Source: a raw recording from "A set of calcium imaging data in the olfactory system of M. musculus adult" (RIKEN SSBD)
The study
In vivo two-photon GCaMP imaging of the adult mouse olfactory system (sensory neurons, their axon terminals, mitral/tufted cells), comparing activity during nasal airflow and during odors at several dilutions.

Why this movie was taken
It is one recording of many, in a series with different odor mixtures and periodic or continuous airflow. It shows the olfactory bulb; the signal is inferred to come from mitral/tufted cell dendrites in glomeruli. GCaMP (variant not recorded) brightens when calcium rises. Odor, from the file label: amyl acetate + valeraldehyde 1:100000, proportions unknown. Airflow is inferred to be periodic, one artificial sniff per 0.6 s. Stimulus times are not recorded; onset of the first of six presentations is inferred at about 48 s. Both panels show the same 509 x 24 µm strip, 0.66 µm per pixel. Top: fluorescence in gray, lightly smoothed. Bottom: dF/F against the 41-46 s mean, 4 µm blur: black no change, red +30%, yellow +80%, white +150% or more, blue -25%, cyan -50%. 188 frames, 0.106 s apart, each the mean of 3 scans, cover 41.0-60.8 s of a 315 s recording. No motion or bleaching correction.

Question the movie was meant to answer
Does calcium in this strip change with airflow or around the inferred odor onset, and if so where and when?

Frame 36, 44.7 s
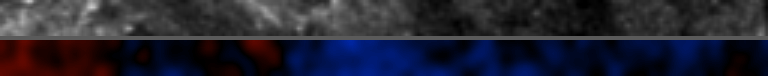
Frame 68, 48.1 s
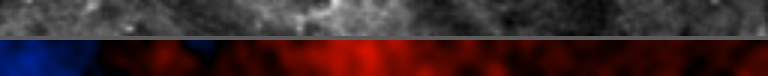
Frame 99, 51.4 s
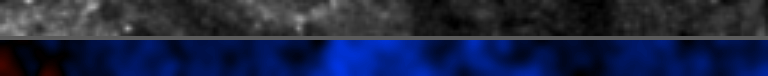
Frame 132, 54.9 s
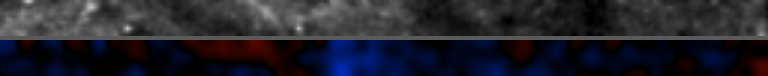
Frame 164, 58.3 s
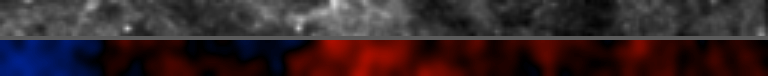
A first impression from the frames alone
The odor response is a short burst with two peaks that fall at the phase of the airflow peaks. Seen in frames: the kymograph shows two bright epochs, near 49.1-49.3 and 49.75-49.95 s, with a partial dip between them and a weaker tail to about 50.6 s. Counting 0.6 s steps from the 48.1 s airflow peak gives 49.3, 49.9 and 50.5 s, so both peaks and the tail bump lie close to the expected phase. From the notes, continuous airflow at the same site also gives two peaks about 0.6 s apart, so matching phase here does not prove that separate sniffs make them. Inference: the candidates are pulsed odor supply, an inhibitory rebound within the glomerulus, and self-sustained bursting of external tufted cells. Only two strong peaks also implies a short odor pulse or fast termination.

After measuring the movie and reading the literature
Two-peak odor response, likely two odor pulses
In three recordings of one strip of mouse olfactory bulb, a smell set off two short calcium bursts about 0.6 s apart, with or without pulsed air, so separate sniffs are not needed; two pulses of odor are the likeliest cause, but the odor supply was not recorded.

The odor supply was not recorded, so the cause cannot be tested here. What is seen is that mitral/tufted calcium in this strip answers the odor with two brief bursts in 3 of 3 movies opened, all first presentations at one site. In the main movie, at 205-270 µm, dF/F peaks at +124% at 49.26 s and +119% at 49.83 s. Two pulses fit better than one long pulse in 3 of 3 movies.

Across the strip the count is less clean than I first wrote. After subtracting the airflow rhythm, exactly two peaks remain in 21 of 24 bins (movie 30), 18 of 24 (movie 32) and 20 of 21 responsive bins (movie 29); the other responsive bins show one.

The peaks match airflow phase at most sites, but not in the 3 bins at 0-60 µm, where the airflow rhythm is nearly opposite and the odor peaks are still close in time to the others. Odor bursts therefore do not follow each site's airflow phase.

Under continuous airflow the 0.6 s rhythm is absent, yet two bursts occur at 50.10 and 50.69 s. Intervals are 0.593±0.022 s there and 0.574±0.016 and 0.579±0.015 s with pulsed air. Separate air pulses are thus not needed for two bursts, on the evidence of one continuous movie.

Pulsed odor supply is the best explanation, at about 70%, and is inferred. It is economical because timing repeats and is shared. Measurements against a simple version are: one-peak bins; intervals of 0.47-0.74 s between bins; a continuous trace that needs gains of 1.47 and 0.39 at 0-60 µm; and a longer tail with pulsed air, so the third bump is not airflow ripple alone. Circuit rebound or shared bursting (15%) and valve pressure (8%) remain open.

Averaging three scans limits the interval's precision; it does not explain bursts this large. Shifts are at most 0.6 display px. The gray panel gives the same times but about twice the dF/F, so the percentages depend on offset. The excerpt hides the five later presentations.

The nearest paper opened, PMC9145232, already shows mitral/tufted cells following odor pulses at 2 Hz under near-constant flow. The probable source, Iwata et al. 2017, was not read. What remains as new is modest: the second burst is about half the first at 371-435 µm and about equal at 201-265 µm in 3 of 3 movies, with profiles correlating 0.90-0.94. Its cause is untested.

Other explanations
1. Circuit rebound or tufted cell bursting after one odor pulse, about 15%. For: two bursts survive continuous flow; one-peak bins exist. Against: no ongoing rhythm and no third event in continuous flow; interval close to the apparatus period. A shared network rhythm is not excluded.
2. Pressure pulses from the odor valve, about 8%. For: would be synchronous. Against: much larger than responses to the regular air pulses. Untested: no blank odor.
3. Two sniffs drawing one steady odor supply, about 5%. For: phase match at most sites; longer tail with pulsed air. Against: the pair in 1 of 1 continuous movie.
4. Motion, averaging or display artefact, under 2%. Against: shifts at most 0.6 display px, gray panel agrees. Averaging 3 scans smooths the dip and limits interval precision but would not make two peaks of this size.

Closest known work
Nearest: PMC9145232 (opened, passages): mouse mitral/tufted membrane potential coupled to odor pulses in 29/70 cell-odor pairs at 2 Hz and 24/70 at 20 Hz, with roughly constant air flow. Same: bulb output follows pulsed odor near this rate. Differs: electrophysiology, measured odor, breathing animals.
PMC8127944 (opened, passages): mitral/tufted glomerular calcium follows odor fluctuations in plumes; awake mice, natural plumes.
PMC3027679 (opened, passages): continuous nasal airflow gave no slow rhythm in rats; LFP.
PMC6597857 (opened, passages): inhalation-linked mitral/tufted calcium responses can be multiphasic; keeps circuit rivals open.
PMC12506969 (opened, passages): summarises Iwata 2017.
PMC7378796 (opened, passages): sniff-locked GCaMP signals lag firing by 75-100 ms.
PMC7335155 (opened, passages): odor antagonism; only cites Iwata 2017.
Left as new: only this strip's repeatable map of how much the second burst weakens.

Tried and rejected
'Exactly two peaks in every responsive region', written in my first version: counted and rejected; 21/24, 18/24, 20/21 after airflow subtraction, fewer without it in the periodic movies.
Third bump as airflow ripple alone: not enough; a longer tail remains in movies 30 and 32.
One long pulse at 205-270 µm: fits worse in 3 of 3 movies.
A 0.6 s rhythm in continuous flow: not found; the same fit finds it in both periodic movies.
A place-specific interval: profiles do not repeat consistently (correlations -0.27, 0.59, -0.01).
A fixed phase to each location's airflow peak: rejected at 0-60 µm.
Motion, repeats, saturation: not the cause.
Movie 31: not available. Source paper: not found (a related paper, 11, 27).

